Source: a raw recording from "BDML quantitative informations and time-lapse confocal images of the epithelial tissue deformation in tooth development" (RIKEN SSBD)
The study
The project concerns how epithelial tissue deforms during mouse molar development. This file is one of three short, high-magnification recordings, inferred to compare cell motility in three regions: dental lamina, enamel knot and growing epithelial apex. Each movie is a different region, not a replicate, and none is a control.

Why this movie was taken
It is inferred to represent the growing epithelial apex on the lingual side (file label 'Limgual'). Living epithelial cells of an embryonic molar tooth germ were filmed ex vivo, in a single confocal plane with a 100x oil objective. Top, green: YFP, inferred to be YFP-actin, in a random subset of cells to show their outlines; dark areas can hold unlabelled cells. Bottom, grey: transmitted light, same field and time. Each panel is 33.4 x 17.8 µm (0.0653 µm per pixel). There are 75 frames, 1.67 s apart, 0 to 124.7 s, each the mean of 4 scans. No stimulus, drug or bleach is recorded; stage, time in culture and orientation are unknown. Drift and bleaching are uncorrected, so whole-field changes may be stage or focus drift, and overall dimming need not be biological. Brightness is not comparable between recordings.

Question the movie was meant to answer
What, if anything, do the outlines, shapes and positions of epithelial cells in this region do over about two minutes?

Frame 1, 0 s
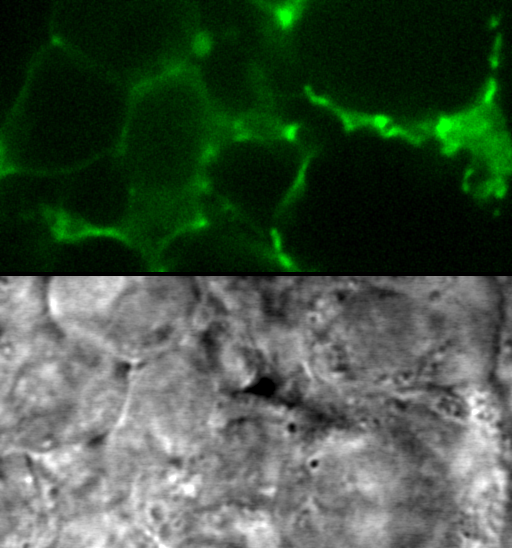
The tooth germ epithelium grows into the jaw mesenchyme as a sheet of tightly adhering cells. In epithelia generally, an actin cortex under each membrane, coupled to neighbours through cadherin junctions, sets cell shape, and actin polymerisation and myosin contraction let cells protrude, shorten junctions and exchange neighbours. At a growing apex, such motility could help the tissue extend alongside cell division. This recording asks whether cells here remodel their edges within two minutes, too short to follow tissue growth itself.

At the start, the labelled cells show two architectures. On one side, polygonal cells roughly 8 µm across meet at shared borders, with the presumed YFP-actin thin along the edges and stronger at some corners, as expected of a packed epithelium. On the other, a much brighter cell sends a ragged process about 9 µm long between two dark territories, and a second, thinner arm along another border. Transmitted light shows cell material in those territories, so they are probably unlabelled cells rather than lumens. The process's bright knots and small side projections suggest local actin accumulation or membrane ruffling, though brightness also depends on each cell's expression. One frame cannot tell whether these are active protrusions or stable, squeezed cell margins.

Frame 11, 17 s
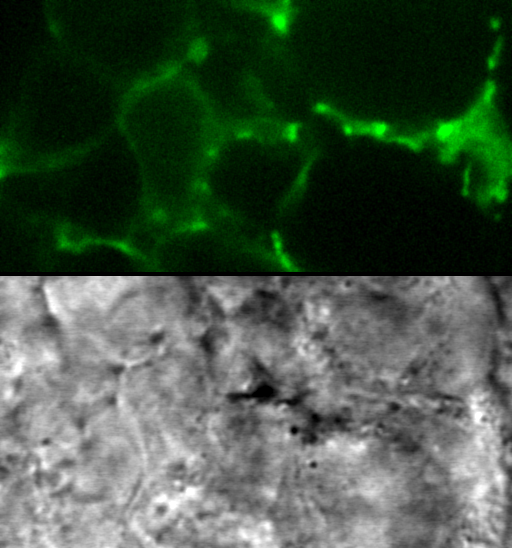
The epithelial cells here change their outlines within seconds, and neighbouring regions do so differently. In the packed group, the lower flank of the central labelled cell turns from broad and hazy into a narrow, inward-slanting edge by about 12 s, while an unlabelled neighbour's profile enlarges beside it from a small rounded outline and bows their shared border. At the same time, the outer cell beside them loses ground: its face against the central cell shortens from 4-5 µm to about 2 µm between 8 and 17 s. The neighbour may be bulging sideways through cortical tension or pressure, or sliding up into the focal plane. The fading of the outer cell's borders favours movement in depth, but the bright cell stays sharp and nearly in place, so uniform drift or focus change cannot explain everything.

The bright cell's long process, whose base nearly holds, folds its upturned tip down from about 8-10 s and loses roughly 0.8 µm of visible length by 17 s. Actomyosin pulling or net actin disassembly could retract it, though its tip may only have tilted out of the plane. A thin presumed YFP-actin finger under the cell lengthens from about 1.6 to 2.2 µm.

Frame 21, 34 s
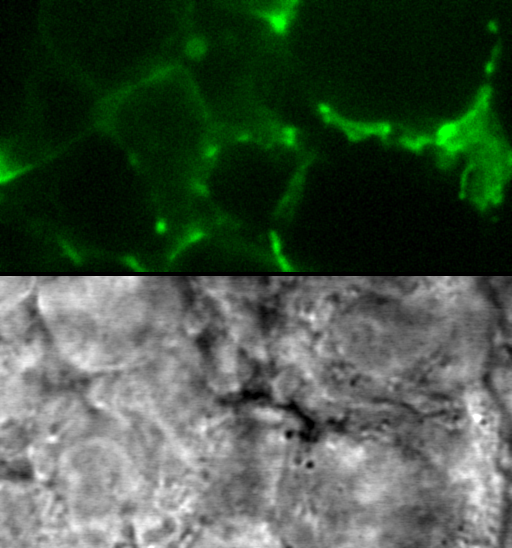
The packed epithelial cells keep reshaping, now mostly around one meeting point. From about 20 s the upper-left corner of the central labelled cell slides outward by roughly 1.4 µm, so the cell widens there while its flank slants down to a lower corner, where presumed YFP-actin sharpens into a spot by about 25 s. The border leading away from the moving corner straightens, as it would under rising tension. Actomyosin could be pulling the corner along, or neighbours could be pushing it; the outer cell's shortened face stays near 2 µm, and no contact is visibly gained or lost.

Depth complicates this. The flank fades, and by 34 s a rounded outline, probably a nucleus, appears in the unlabelled neighbour. The cells have therefore probably also moved through the plane, which weakens the idea that this neighbour enlarged purely by bulging sideways.

The bright cell's process loses only about 0.3 µm more, but presumed YFP-actin between its middle and its base falls by nearly half from 17 to 24 s and stays low, so it now looks like two segments. That stretch has probably thinned or left the plane. The middle knots merge, and the finger beneath the cell joins its lobe by 34 s.

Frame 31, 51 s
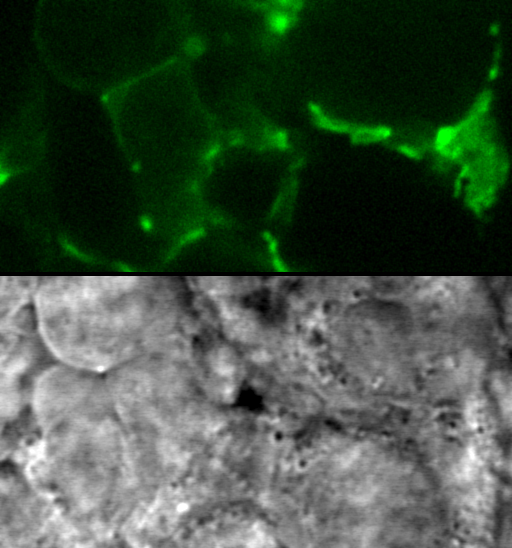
The unlabelled neighbour now appears to push through to the upper cell, while the outer cell loses its contact with the central cell: the first apparent neighbour exchange here. Until about 42 s a wedge of labelled margin, with a thin border running outward from it between the outer cell and the neighbour, kept the upper cell and neighbour apart. By 45 s the wedge has narrowed to a sharp corner about 1.5-2 µm closer to the upper cell, with the thin border still attached; by 47-49 s that border has swung outward, and the upper cell's rounded edge lies against the neighbour in transmitted light. The central cell's flank becomes a straight line of presumed YFP-actin.

Junction shortening and neighbour exchange could do this, but the neighbour's probable nuclear outline grew over the same seconds, so it is more likely cells sliding in depth, bringing an existing contact into the plane. A real exchange would need other planes to prove.

The bright cell's process smooths, and its tip moves outward about 0.6 µm while its base nearly holds. Nearby actin spots move similarly, so the tip may be carried by neighbours rather than driven by protrusion.

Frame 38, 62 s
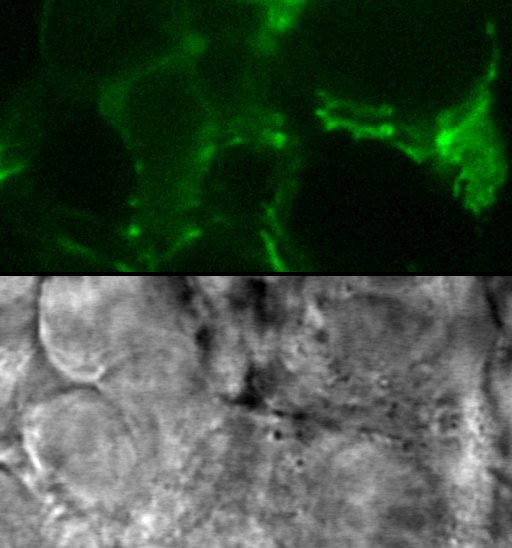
The unlabelled neighbour rounds up in profile instead of pushing further toward the upper cell. From about 57 s its lobed outline becomes one convex arc, enclosing a large circular outline, probably its nucleus. Its upper margin curves away, so the cleft beside the upper cell widens and their contact shrinks to little more than a point by 61-62 s. The central labelled cell's flank, straight at 51 s, bows inward by roughly 0.5-1 µm, and its sharp corner broadens into a hazy wedge from about 59 s. Cortical tension or pressure could round the neighbour, but a wider slice through a curved cell, sliding past in depth, would look the same. The reopened wedge weakens the idea of a lasting neighbour exchange.

Between 61 and 62 s the bright cell's process appears as two parallel strands about 1.4 µm apart. Spots and borders in the packed group and the bright cell's own edge are doubled in the same direction by a similar distance, so the whole tissue has moved abruptly while this frame was being averaged; the process has not split or branched.

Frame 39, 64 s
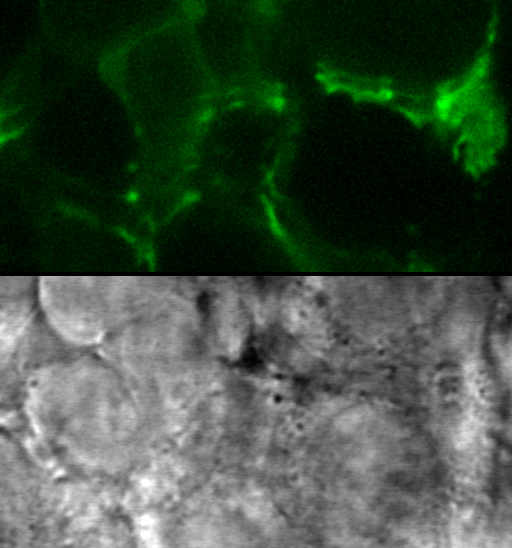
The epithelium here is carried as one piece: in a single 1.7 s step the packed group, the bright cell and the transmitted-light structures all shift about 2.35 µm in the same direction, with spacing between corners, spots and the process's base kept to within a few tenths of a micrometre. Crawling cells or exchanging neighbours would change those distances, so this is probably a stage or whole-explant jolt. The doubled process and spots, now about 1 µm apart, again reflect motion during averaging.

Beneath that movement, the unlabelled neighbour stays rounded but no longer clearly touches the upper cell. The central cell's hazy wedge and the returning outer cell lie between them, and a short face under 1 µm long joins the two old corners in transmitted light. The contact gained at 45-49 s has thus been undone within about 20 s, which fits depth motion better than a completed exchange.

The shift brings new edges into view: labelled borders converge on a vertex below the central cell, and faint, motion-blurred label appears beneath the large dark territory, too indistinct to size the cell inside it.

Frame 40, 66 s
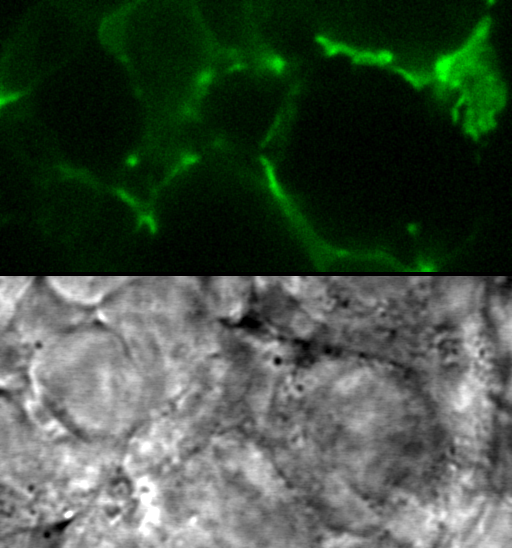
The epithelium is still being carried as one block, with little independent remodelling. The packed group, the bright cell and the transmitted-light structures move another 2.4 µm the same way, and their spacing is nearly unchanged. That amounts to roughly 4.8 µm in about 3 s, which again fits a stage or explant jolt. The unlabelled neighbour keeps its round probable nucleus. The labelled border between it and the outer cell is visible again, reaching the central cell's wedge, so outer and central cells now share a face of roughly 1.3 µm, and the neighbour is separated from the upper cell.

The shift exposes more of the large dark territory. Labelled margins now trace its side and lower rim, and transmitted light shows a rounded, textured body inside, so it is probably one large unlabelled cell, about 12 µm across, held between labelled neighbours.

The bright cell's process is a single, mostly smooth strand once more, as expected if its doubling came from motion during averaging. Presumed YFP-actin fades along the central cell's flank, perhaps through a depth change.

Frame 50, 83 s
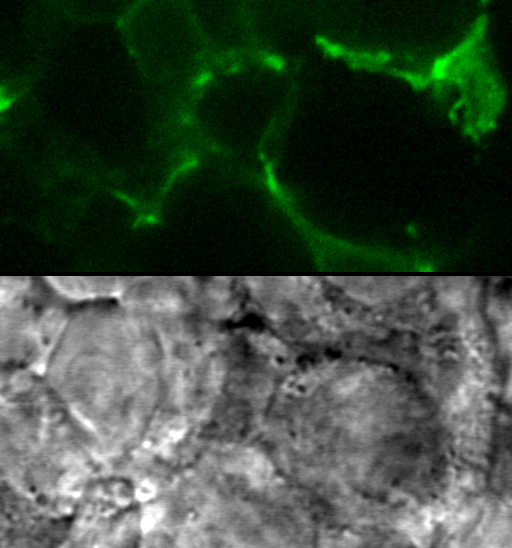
The jolt has ended: the bright cell, its process's base and the large unlabelled cell nearly hold their positions, while the packed group still changes profile. Between 69 and 78 s the labelled border of the outer cell sweeps outward and fades, and the outer cell again loses its face against the central cell. The unlabelled neighbour, rounded and separated from the upper cell at 66-69 s, becomes a polygon about 10 µm long by 74 s and abuts the upper cell along a flat interface, roughly 2 µm across at 74 s and just over 3 µm by 83 s. The central labelled cell's hazy wedge gives way to a sharp corner with thin presumed YFP-actin borders, one following that interface.

Two cells pressed or adhering together would flatten like this. However, the same contact was gained near 45-49 s and undone by 66 s, and labelled margins and a spot near the neighbour's lower side fade now. A back-and-forth change of the plane through existing faces is therefore more likely than a second neighbour exchange.

The large cell's lower labelled rim straightens. The process broadens and shortens by only 0.2-0.3 µm, while the finger beneath the bright cell kinks near its middle.

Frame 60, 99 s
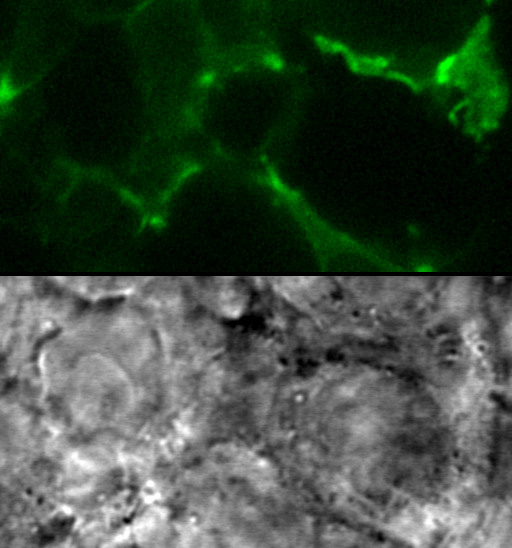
The packed epithelial group keeps changing profile, and the unlabelled neighbour turns from polygon towards rounder. It holds its pointed outline until about 88 s; by 91-94 s its outer corner blunts, its straight lower face breaks up and its tip disappears, while a curved inner outline, probably nuclear, sharpens. Its flat interface with the upper cell persists, but the outer cell's labelled border returns and lengthens toward that interface from about 89 s. Meanwhile a labelled border reappears beneath the neighbour, and presumed YFP-actin fades along the central cell's flank. Cortical tension could round a cell, but faces emerging as others vanish better fits a gradual passage through depth.

The lower vertex of this group moves roughly 0.4 µm towards the bright cell, which itself moves about 0.2 µm the same way. The tissue is mostly being carried along, with only slight deformation or tilt.

The bright cell's process keeps its tip position, but its link beside the cell body dims to a near-gap. The neck has probably thinned or left the plane; nothing shows that the process was severed. The finger beneath the cell is now bent into a hook, a local change of presumed YFP-actin shape within an almost stationary cell.

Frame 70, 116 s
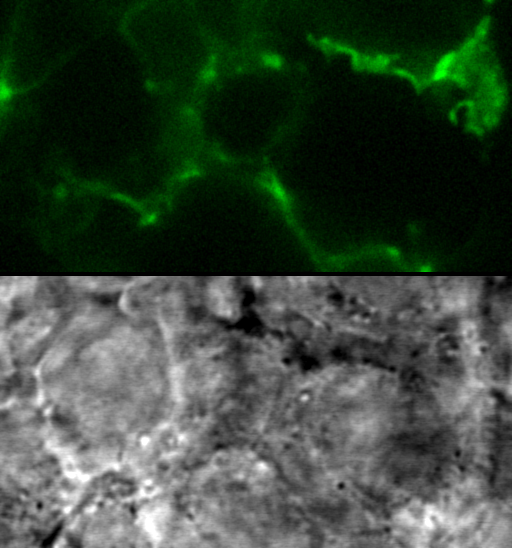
The packed group still appears to be passing through the imaging plane, and the unlabelled neighbour's profile turns polygonal again. Its small curved inner outline fades by 103-108 s and a broader disc, probably a wider nuclear slice, replaces it. A straight outer face closes by 108 s, and a border radiating from its outer corner appears by 111 s. The outer cell's labelled border now reaches the central cell's corner, by about 110-113 s, and the neighbour's flat interface with the upper cell shrinks and blurs as outer and central cells regain a short face of roughly 1 µm. The same two cells thus part and meet again, which argues against steady junction contraction, although the cells could also be shifting locally.

Between 104 and 108 s, the labelled wedge below the large unlabelled cell narrows to a thin margin, which then turns into an arched border. The wedge may be withdrawing, or its flared base may have left the plane.

The bright cell's link to its process is continuous again, so the 99 s near-gap was not a break. The process's faint, thin tip reaches outward by roughly 0.8 µm by 110 s and draws back about 0.5 µm by 116 s: a brief small protrusion, or a tip tilting in and out of the plane.

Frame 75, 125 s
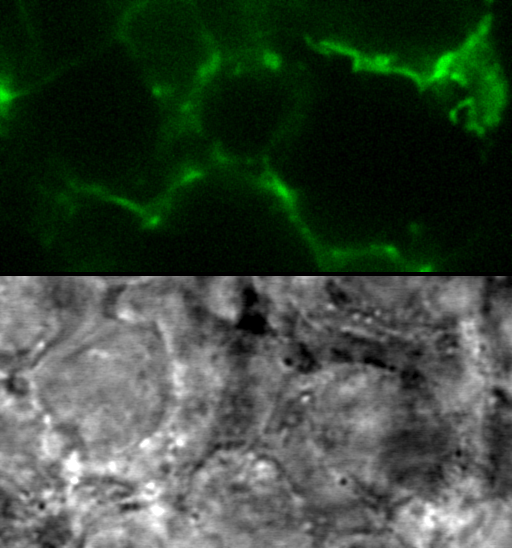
The packed cells still seem to pass through the imaging plane, most rapidly around the unlabelled neighbour. Between 118 and 121 s, the dark cleft below it vanishes, its slanted lower face flattens, and the adjoining outer cell changes profile. The outer cell's border now runs straight to the central cell's corner, their shared face grows to about 1.5 µm, and the neighbour has lost its flat interface with the upper cell. The pale disc broadens until it nearly fills the neighbour, probably a wider nuclear slice. Presumed YFP-actin fades from the hazy labelled area beside the neighbour, where a corner spot shifts inward by about 0.6 µm. Faces appearing and vanishing together fit local tilt or sliding in depth better than contraction of one junction.

The bright cell and the large unlabelled cell nearly hold their places. The bright process thins slightly but its tip barely moves, so the brief extension at 110 s did not resume.

Over two minutes, the best candidates for true margin movement are in the bright cell: its process bends, shortens and briefly re-extends, and the finger beneath it lengthens and curls into a hook. The packed group's contacts twice swap and swap back, which one plane cannot turn into crawling, and no neighbour exchange is established.

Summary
The tooth germ epithelium is a sheet of tightly adhering cells. In epithelia generally, cortical actin, myosin and cadherin junctions set cell outlines. Here labelled cells, unlabelled neighbours and one bright cell with a process about 9.5 µm long stay closely packed. From 8 to 17 s the process folds its tip and shortens by roughly 0.8 µm; its length then varies between about 8.4 and 9.7 µm, with no net extension. A finger beneath the bright cell lengthens, joins the cell's lobe and curls into a hook.

In the packed group, the face between the central labelled cell and the outer cell shortens from 4–5 µm to nothing by 45–49 s, and an unlabelled neighbour reaches the upper cell. By 64–66 s the first contact is back; by 74 s it is lost again, and by 116–125 s it has returned. The neighbour's nuclear outline changes over the same periods, pointing to movement through the imaging plane. Between 61 and 66 s the whole tissue shifts about 4.8 µm, probably a stage or explant jolt, while the bright cell and the large unlabelled cell otherwise nearly hold their places.

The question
The movie answers partly. Cell outlines and positions do change within seconds, by roughly 0.5–2 µm locally, and unequally: the packed group changes most. Its contact swaps look like neighbour exchange, but each one reverses within tens of seconds. In molar placodes, intercalating cells with lamelliform protrusions were followed over hours [PMC4784948], and a shortening Drosophila junction took about 8 minutes [PMC5589913]. Reversible swaps this fast are more likely tilt or sliding in depth, although failed, wobbling junction contractions also reverse in that fly tissue when Rab35 is lost. The best candidates for true margin movement are the process and the hooking finger, in a nearly stationary cell. Even these could include tilt. The 61–66 s displacement is not motility. The recordings from the other two regions show no such jolt and far steadier outlines, which marks this explant as unusually mobile but does not show that its cells are more motile. No lasting neighbour exchange or division is established.

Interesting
1. A small unlabelled cell, roughly 6 µm across, keeps a fairly rounded profile between the changing packed group and the steadier bright cell. Adhesion or cortical stiffness may differ locally, or the tissue may tilt there. Persistence: fairly sure; mechanism: low confidence. Test with fast z-stacks and a membrane label in all cells, then junction ablation.

2. The bright process lies between two unlabelled cells. Its presumed YFP-actin knots merge, it looks split into two segments from about 24 s and is continuous again by about 69 s, and the nearby finger hooks. These could be ruffling protrusions probing neighbours, or squeezed cell margins seen at changing depth. Rearrangement: moderately sure; function: unsure. Test with 3D membrane imaging, actin photobleaching, and Arp2/3 or myosin inhibition.

3. In transmitted light, a dark wedge persists beside the small unlabelled cell, and dark granules line the process's border. They could be an intercellular gap, vesicles, lipid droplets or dying-cell debris. Presence: fairly sure; identity: very unsure. Test with extracellular dextran, lipid and endosome dyes, and cleaved caspase-3 staining.

